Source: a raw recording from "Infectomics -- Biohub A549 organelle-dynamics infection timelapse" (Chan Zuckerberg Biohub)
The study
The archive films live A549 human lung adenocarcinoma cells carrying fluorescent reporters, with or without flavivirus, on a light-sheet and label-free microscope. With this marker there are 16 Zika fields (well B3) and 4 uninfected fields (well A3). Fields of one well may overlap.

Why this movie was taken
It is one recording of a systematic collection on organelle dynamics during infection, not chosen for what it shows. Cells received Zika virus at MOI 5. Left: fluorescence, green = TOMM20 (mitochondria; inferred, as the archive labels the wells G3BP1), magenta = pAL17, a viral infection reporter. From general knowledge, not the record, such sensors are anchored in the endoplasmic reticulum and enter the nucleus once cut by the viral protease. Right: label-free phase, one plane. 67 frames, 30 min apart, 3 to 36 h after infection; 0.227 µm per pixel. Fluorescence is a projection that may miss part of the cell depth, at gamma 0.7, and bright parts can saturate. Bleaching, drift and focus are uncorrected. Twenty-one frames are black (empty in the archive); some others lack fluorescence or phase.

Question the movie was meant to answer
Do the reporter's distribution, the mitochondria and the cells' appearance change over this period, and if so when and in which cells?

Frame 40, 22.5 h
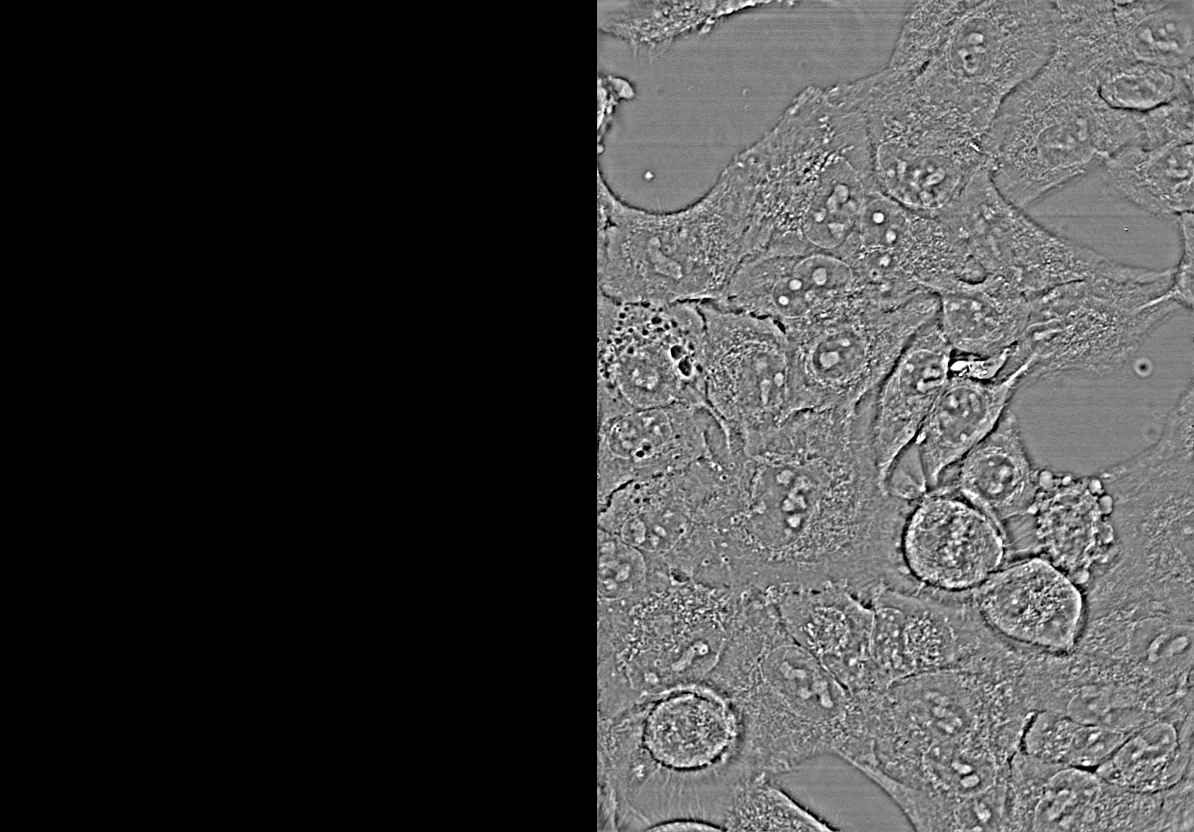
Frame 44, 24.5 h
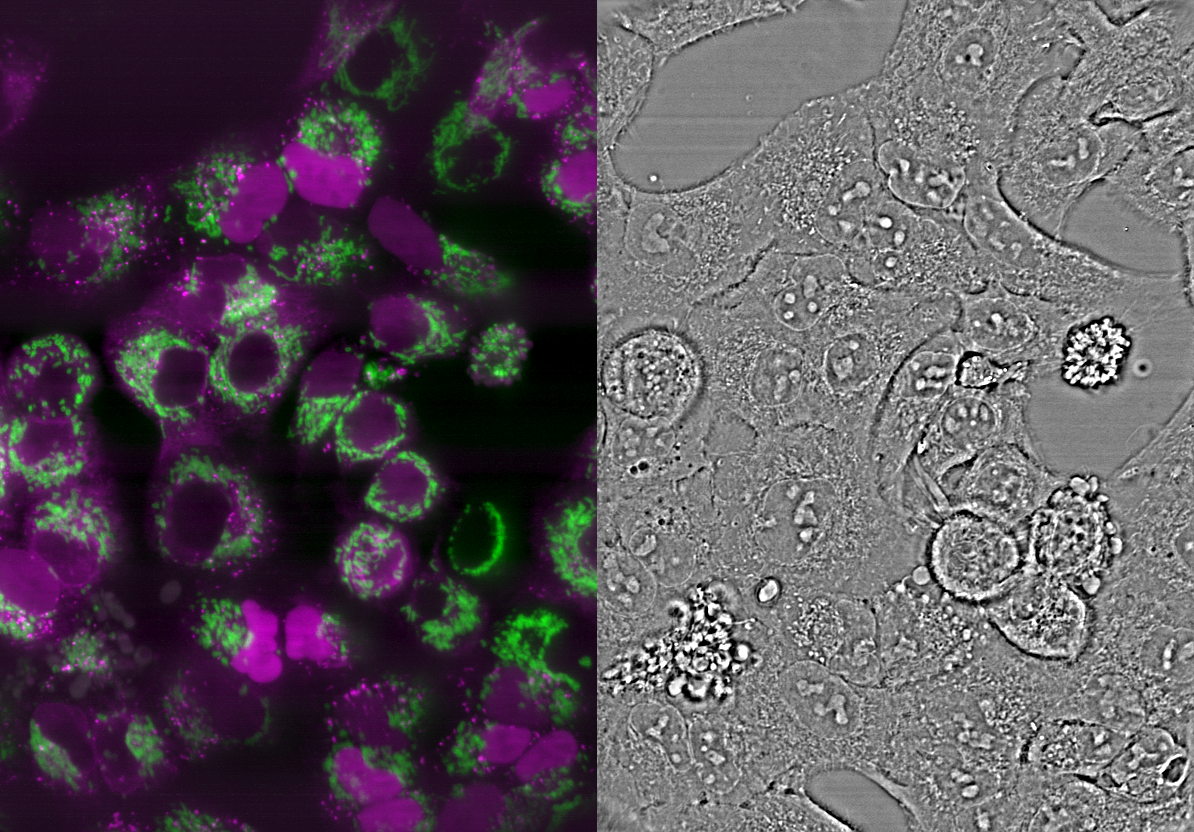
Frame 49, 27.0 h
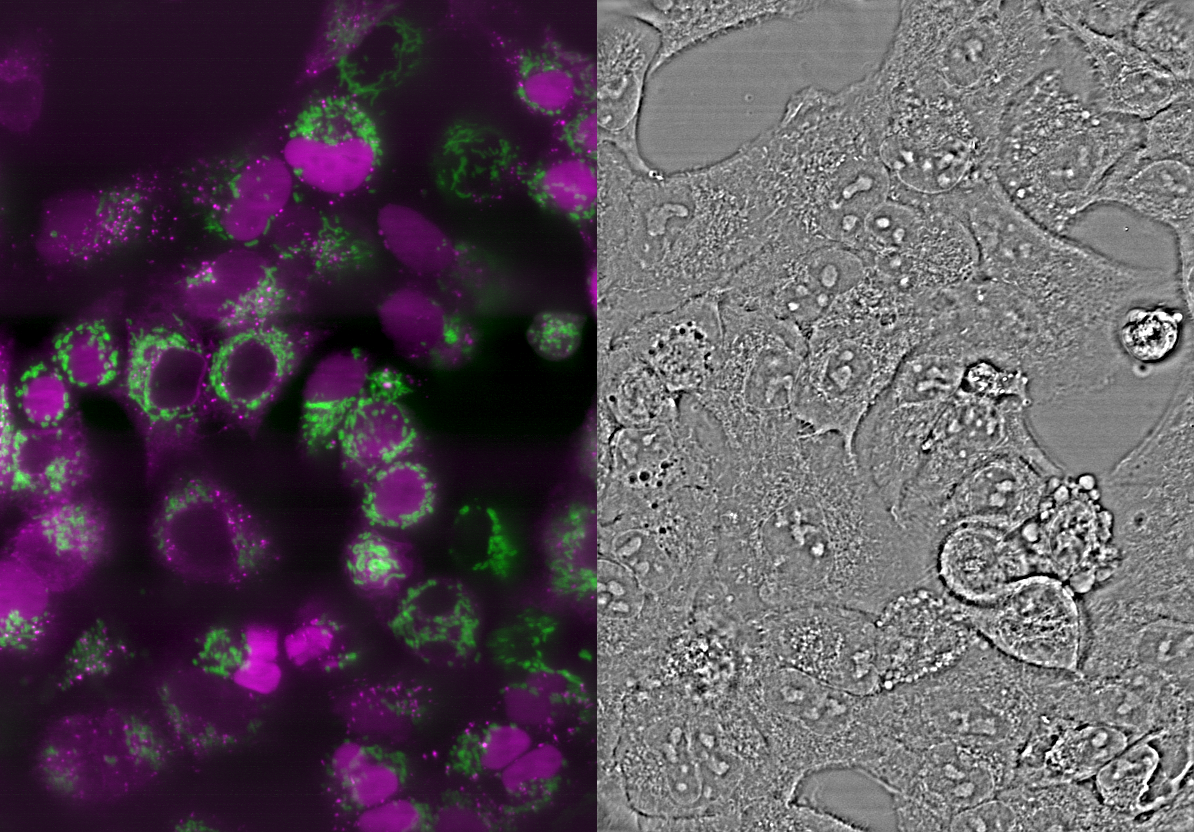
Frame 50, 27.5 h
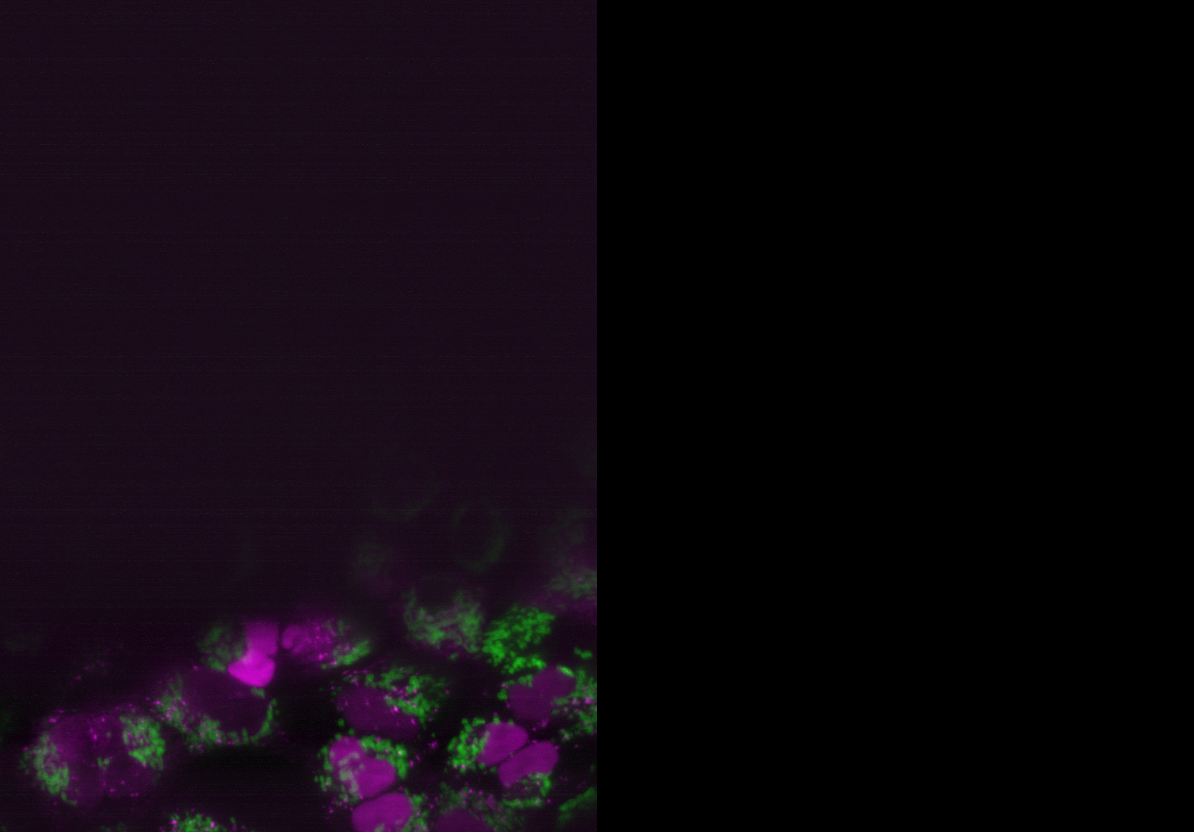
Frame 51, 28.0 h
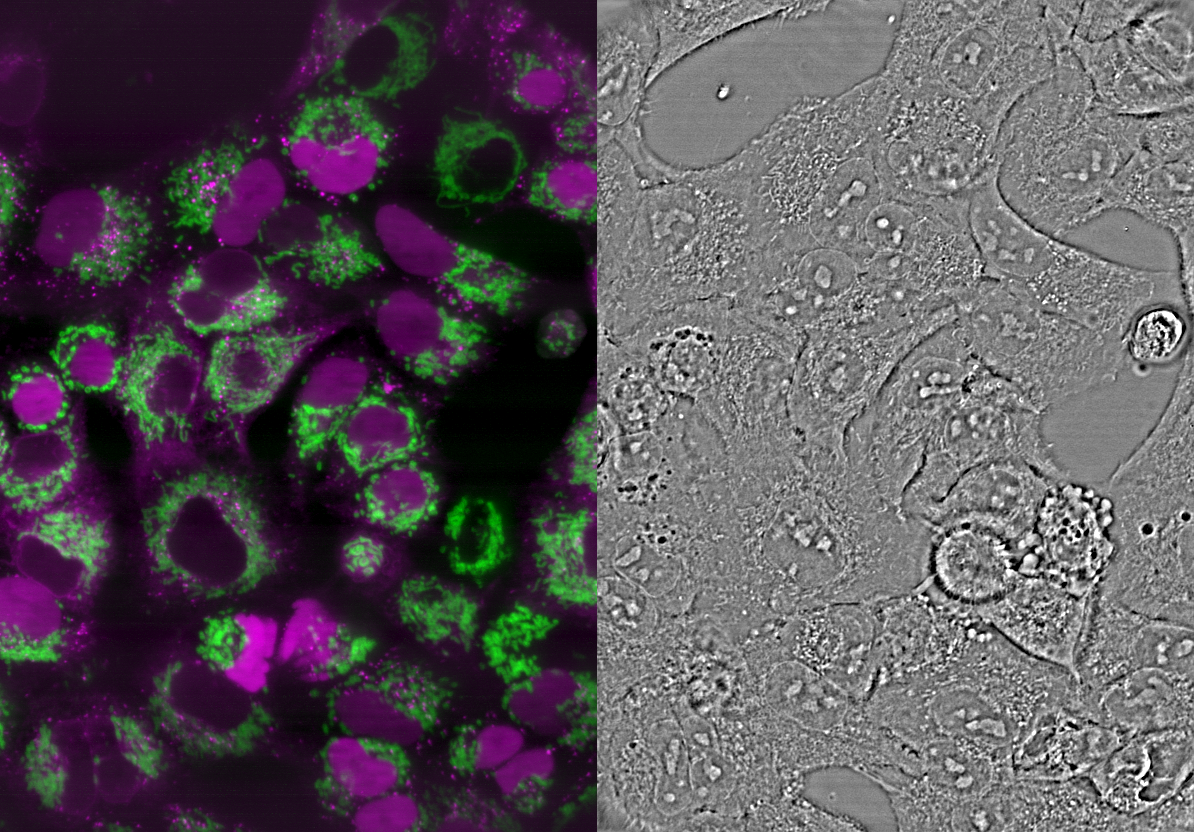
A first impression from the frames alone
A binucleate cell stays round for about 8 h, never visibly divides, then respreads with two rebuilt, dark nuclei. Seen: two nuclei share one cell until 20.5 h and the cell is round by 22 h. From 24.5 to 29.5 h TOMM20 packs into a small ball with curled rings, and no nuclear shadow is visible. By 31.5 h two unequal pAL17-rimmed dark compartments are present; they reach similar size by 33 h and show nucleolus-like bodies by 36 h. Established: prolonged mitosis can end in slippage without division. Inference: the return of rims only after rounding suggests that nuclear envelopes were lost and rebuilt, so this is more likely slippage or regressed division of a tetraploid cell than stress rounding. The dark nuclei give no sign of protease, so Zika need not be the cause.

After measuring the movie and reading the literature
Binucleate cell rounds for hours without dividing
In a culture given Zika virus, one cell that already had two nuclei rounded up as if to divide, stayed round for 8 to 10.5 hours with no nuclei visible, was not seen to split, and then flattened again as one cell with lobed nuclei.

What could not be tested comes first: there is no DNA or spindle marker, no unprojected stack, and two black frames fall just before the cell's nuclei return. The claim concerns one cell.

That cell has two nuclei in one body from the first frame to 21.0 h. At 22.0 h it is a sphere with retraction fibres. Phase shows a row of bright bars across its centre, and the pAL17 channel one small dark patch of 38 µm² where there had been two nuclei. Similar bars appear in a cell of another field of this well that divided within about an hour (frame 50). Entry into mitosis is the best reading, although the bars are clear in one frame only.

The cell is still round at 30.0 h and spreading at 31.5 h, so it was round for 8.0 to 10.5 h with no furrow in any recorded frame. Ten divisions dated in four other movies, seven with Zika and three without, took about 0.5 to 2.5 h. One in the main movie took between 2.0 and 4.5 h.

From 24.5 to 30.0 h no nuclear shadow was found in 8 of 8 frames, but the measurement found a neighbour's nucleus in only 4 of those. The projection could hide nuclei in a tall cell. A comparison cell in the same well cuts both ways: it shows its nucleus while round for many hours, then seems to lose it for at least 2.5 h, and shows a dark round area again while blebbing. Either it also passed through mitosis or its nucleus was hidden. Loss of nuclear envelopes in the main cell is therefore likely, not shown.

The nuclei that return differ from those before. The first reader saw two of similar size; in detail there are two unequal compartments at 31.5 h and three dark lobes at 33.5-34.5 h, two joined by an isthmus, with infoldings in the other nucleus. This favours exit from mitosis without clean segregation over stress rounding, but an anaphase with a regressed furrow in frames 56-57 remains possible.

The cause is untested. Starting with two nuclei may matter, yet an uninfected cell with a two-part nucleus divided in about an hour. The rebuilt nuclei are dark, so there is no sign of viral protease, and 0 of 5 other movies gave a clear repeat, with 1 ambiguous cell.

The record mentions none of this and has no paper. Mitotic slippage with multinucleate exit is established (PMC4562906). This is one clear example of a known kind of event, with no demonstrated link to Zika.

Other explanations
1. Anaphase with failed or regressed cytokinesis, about 25% (inside the 75%). For: frames 56-57 black just before nuclei return; two main nuclei of similar size at the end. Against: unequal compartments at 31.5 h, isthmus and small extra lobe. 2. Stress rounding with nuclei hidden by the projection, about 20%. For: the projection may not span the cell; the ambiguous cell in field_B_3_000003 (frames 28-35); the bars are clear in one frame only. Against: the same cell showed its nucleus while round in frames 3-26; two smooth nuclei became bridged lobes. 3. Track swap, about 5%: three gaps of 0.5-1.5 h fall in the track, the longest between frames 40 and 44 (2 h between images); position and neighbours match, and no other cell in the crop could replace it. 4. Zika as contributing cause (overlaps the above), about 5%: one cell, dark nuclei, no count by infection status. 5. Light or culture stress as contributor (overlaps): not excluded, although 10 of 10 dated divisions in other movies under the same imaging finished in about 2.5 h or less.

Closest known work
Nearest opened: PMC4562906 (passages around slippage and multinucleat-): live imaging of Ras-induced primary fibroblasts shows prolonged mitotic arrest ending in slippage, with highly multinucleated cells. Same: long mitosis, no division, multinucleate exit. Differs: cell type, trigger, and, as far as read, not a binucleate starting cell. Left as new: only the combination of a binucleate A549 start with an ER and mitochondria view, in one cell. Not opened, search openings only: PMC3208627 (live imaging of tetraploid mitoses by p53 status); PMC7098889 and PMC6274067 (slippage without segregation); PMC4231158 (cytomegalovirus mutant and unscheduled mitosis). Two searches on Zika and mitosis returned no Zika paper; this is a limit of the search.

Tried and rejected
Automatic round-cell detectors did not centre on the target in about half of its round frames; no counts from them are used. The nuclear-area measurement was blind to the neighbour's nucleus in 4 of 8 round frames and returned areas outside cells in several frames; those are not used. The long-round cell of field_B_3_000003 was first called a plain interphase control; on rechecking it is one only for frames 3-26 and ambiguous after, and it is now counted against the reading. A rounding at the edge of field_B_3_001002 (frames 44-48) ends in what looks like cleavage at frame 49, not a repeat; its image is cut by the border. Searches on Zika and mitosis gave nothing on Zika.

